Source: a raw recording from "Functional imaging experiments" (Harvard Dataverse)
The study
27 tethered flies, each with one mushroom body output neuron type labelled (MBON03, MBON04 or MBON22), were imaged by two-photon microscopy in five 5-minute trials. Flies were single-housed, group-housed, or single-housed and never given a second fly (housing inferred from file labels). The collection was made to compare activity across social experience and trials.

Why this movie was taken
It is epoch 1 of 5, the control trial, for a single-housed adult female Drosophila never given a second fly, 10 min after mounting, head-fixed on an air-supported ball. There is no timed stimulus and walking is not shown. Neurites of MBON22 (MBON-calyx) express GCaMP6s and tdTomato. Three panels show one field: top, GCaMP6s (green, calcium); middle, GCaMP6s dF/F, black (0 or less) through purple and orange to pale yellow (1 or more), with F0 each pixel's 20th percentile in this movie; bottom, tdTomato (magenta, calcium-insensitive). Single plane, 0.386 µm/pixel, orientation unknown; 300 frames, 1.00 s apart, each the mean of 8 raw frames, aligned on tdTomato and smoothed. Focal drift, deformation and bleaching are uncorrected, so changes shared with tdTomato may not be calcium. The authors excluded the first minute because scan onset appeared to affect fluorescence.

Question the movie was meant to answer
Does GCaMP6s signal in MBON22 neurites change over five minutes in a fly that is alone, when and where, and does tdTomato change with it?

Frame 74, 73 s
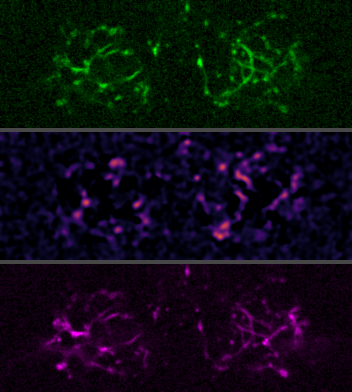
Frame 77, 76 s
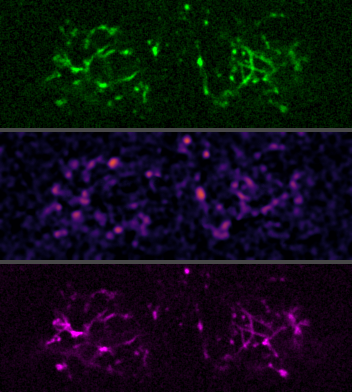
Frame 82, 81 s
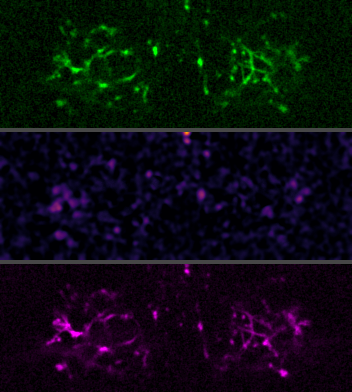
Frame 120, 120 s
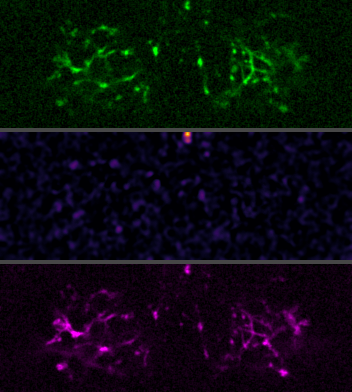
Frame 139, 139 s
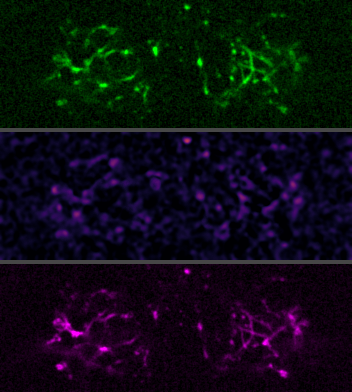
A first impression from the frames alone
The outer neurites of the two arbors show a shared, ongoing GCaMP6s rhythm with no stimulus, while tdTomato stays nearly flat. The notes record both outer edges rising and falling together (high near 79, 154-160, 178-187, 194-200 and 284-301 s; low near 93, 150, 191 and 225 s) by about 20-30% relative to tdTomato, with a left-right correlation near 0.9 at no delay. The clearest case is 191-194 s: in the sheets both outer edges and the lowest outer punctum brighten in dF/F while the field between neurites darkens. The late recovery argues against bleaching. The 58 s depth jump, which hardly changed the edge ratio, argues against displacement. Inference: one bilateral axon or a common drive keeps the sides together, so the outer signal may report a brain-wide or behavioural state rather than local odour input. Main rival: the outer neurites are dim in GCaMP6s, so a small additive change in the GCaMP6s channel background would affect them proportionally more and would also look synchronous.

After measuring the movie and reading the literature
Outer neurites flicker together, left and right
In one fly left alone with no timed stimulus, recorded five times, the outer branches of the labelled memory-centre neurons brightened and dimmed together on the left and right, while the inner branches in the same picture mostly followed a different course.

What is missing comes first: this is one fly, with no calcium-insensitive GFP control, no treadmill trace and no single-cell label. Cause, identity and generality are untested.

The first reader saw the outer parts of two arbors rise and fall together with no timed stimulus. That is there. With local background removed, left and right outer edges correlate at 0.90, and at 0.93 when the outer class is defined by pixel ratio. It recurs in 5 of 5 epochs of this fly: 0.92-0.99 with the class redefined each time, and 0.80-0.97 with the main movie's mask held fixed. The last epoch is weakest, with the two lowest puncta at only 0.35 in fixed boxes.

The reader named a refutation: the correlation should vanish after local background subtraction. It does not. A fixed ratio plus residual background gives 0.33 and a quarter of the amplitude. Removing six tdTomato components leaves 0.94 in the main movie, although they explain 55% of the outer variance in after-1h. Frame averaging, smoothing and alignment cannot link arbors so far apart while sparing the inner neurites, but they do hide any lag below a second.

Three parts of the wording need narrowing. There is no rhythm. tdTomato is not flat in the left lowest punctum, where it varies by 15%. And outer and inner neurites share some slow drift (r=0.44 in the main movie), differing clearly only in the short-term changes. The outer neurites form one mode of a bimodal GCaMP/tdTomato distribution, so they may be an MBON22 compartment or a second cell type.

A behavioural state is a lead, not a result. Field-wide background steps, possibly from movement, predict later outer level in 5 of 5 epochs, strongly in four and weakly in the fifth, whereas the time-reversed proxy does not. Yet the inner class also passes in the fifth epoch, and tdTomato decorrelation shows no positive link in any epoch. Synchrony might simply reflect anatomy, since MBON-calyx terminals are bilateral; that the field shows those terminals is my inference.

The nearest paper opened, PMC10495430, already describes slow, running-related and often bilaterally symmetric activity across the fly brain. What is left as new is the case in MBON22-line neurites and the outer/inner split. The source paper was not found, and only the dataset record was read. I call it a real signal in one fly and a new case of a known kind; here, a single whole-field mask would mix two different signals.

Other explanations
(a) Additive GCaMP background (first reader's main rival): contradicted. Local subtraction leaves r=0.92-0.99; r with background is about 0 in 4 of 5 epochs and 0.22 in 'during'; simulated null gives r 0.11-0.33. About 0.03.
(b) Focus or deformation: tdTomato components explain 12-28% of outer variance in 4 of 5 epochs but 55% in after-1h; left-right r stays 0.93-0.99 after removal. Some shared slow drift is possible. About 0.05 as main cause.
(c) Gain or bleaching: high-pass outer-inner r = 0.01, -0.03, 0.20, -0.02, 0.24, so a channel-wide gain does not fit. Slow raw outer-inner correlation is 0.23-0.44, so a small shared drift, such as differential bleaching, is not excluded.
(d) Identity: an off-target cell type with low GCaMP versus an MBON22 compartment. Bimodal G/R and different time courses fit either; about even.
(e) Unrecorded sensory input common to both sides: cannot be excluded.
(f) One bilateral axon versus common drive: not separable here.
(g) Processing: each frame averages 8 raw frames and is smoothed, which removes fast lags and noise and inflates correlation between neighbouring pixels, but cannot couple arbors about 160 pixels apart. Rigid tdTomato alignment is shared by both sides and by the inner neurites, which do not follow. The dF/F panel was not used for measurement. Averaging hides any lag below 1 s.

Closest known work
Nearest: PMC10495430 (opened at passages). Imaging across the fly brain: most neurons follow running over seconds to a minute, 31% of cells have time constants above 20 s, and small functional clusters are often bilaterally symmetric. Same: slow bilateral spontaneous activity on a ball. Differs: pan-neuronal nuclear GCaMP with measured behaviour. Left as new: the description in MBON22-line neurites and its split by GCaMP/tdTomato class, in one fly.
PMC10168698 (opened at passages): activity in all brain regions rises with walking; no MBON22 result in the passages read.
PMC4273437 (opened at passages): MBON-calyx anatomy with bilateral crepine terminals; no physiology in the passages read.
PMC6395010 (abstract only): activity rises with walking, strongly in dopamine neurons.
PMC7606933 (abstract only): bumblebee mushroom body extrinsic neurons correlate with behavioural state.

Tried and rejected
Periodicity: AR(1) p=0.92, 0.54, 0.16, 0.69, 0.04, with inconsistent periods 20, 48, 34, 48, 34 s; rejected.
tdTomato decorrelation as a movement proxy: no positive relation to outer level in 5 of 5 epochs.
Sign of background steps: 14 upward steps mean outer change +0.025, 14 downward +0.09; several of the 28 events show no rise or a fall (for example -0.19 and -0.14).
Step size vs outer change: r 0.27-0.36 in 4 of 5 epochs, -0.10 in after-2h; inner class also reaches 0.24, p=0.035, in 'during'.
Fixed 5- and 15-s filters were first scanned with uncorrected p values (epoch 5 p=0.06 for both); a check replaces this with a maximum statistic over decay times. It is not corrected across epochs or proxies.
Fixed-region check: left-right falls to 0.80 (mask), 0.68 (edges) and 0.35 (puncta) in after-2h; region misplacement between epochs may contribute but was not measured.
First script failed on a missing library.

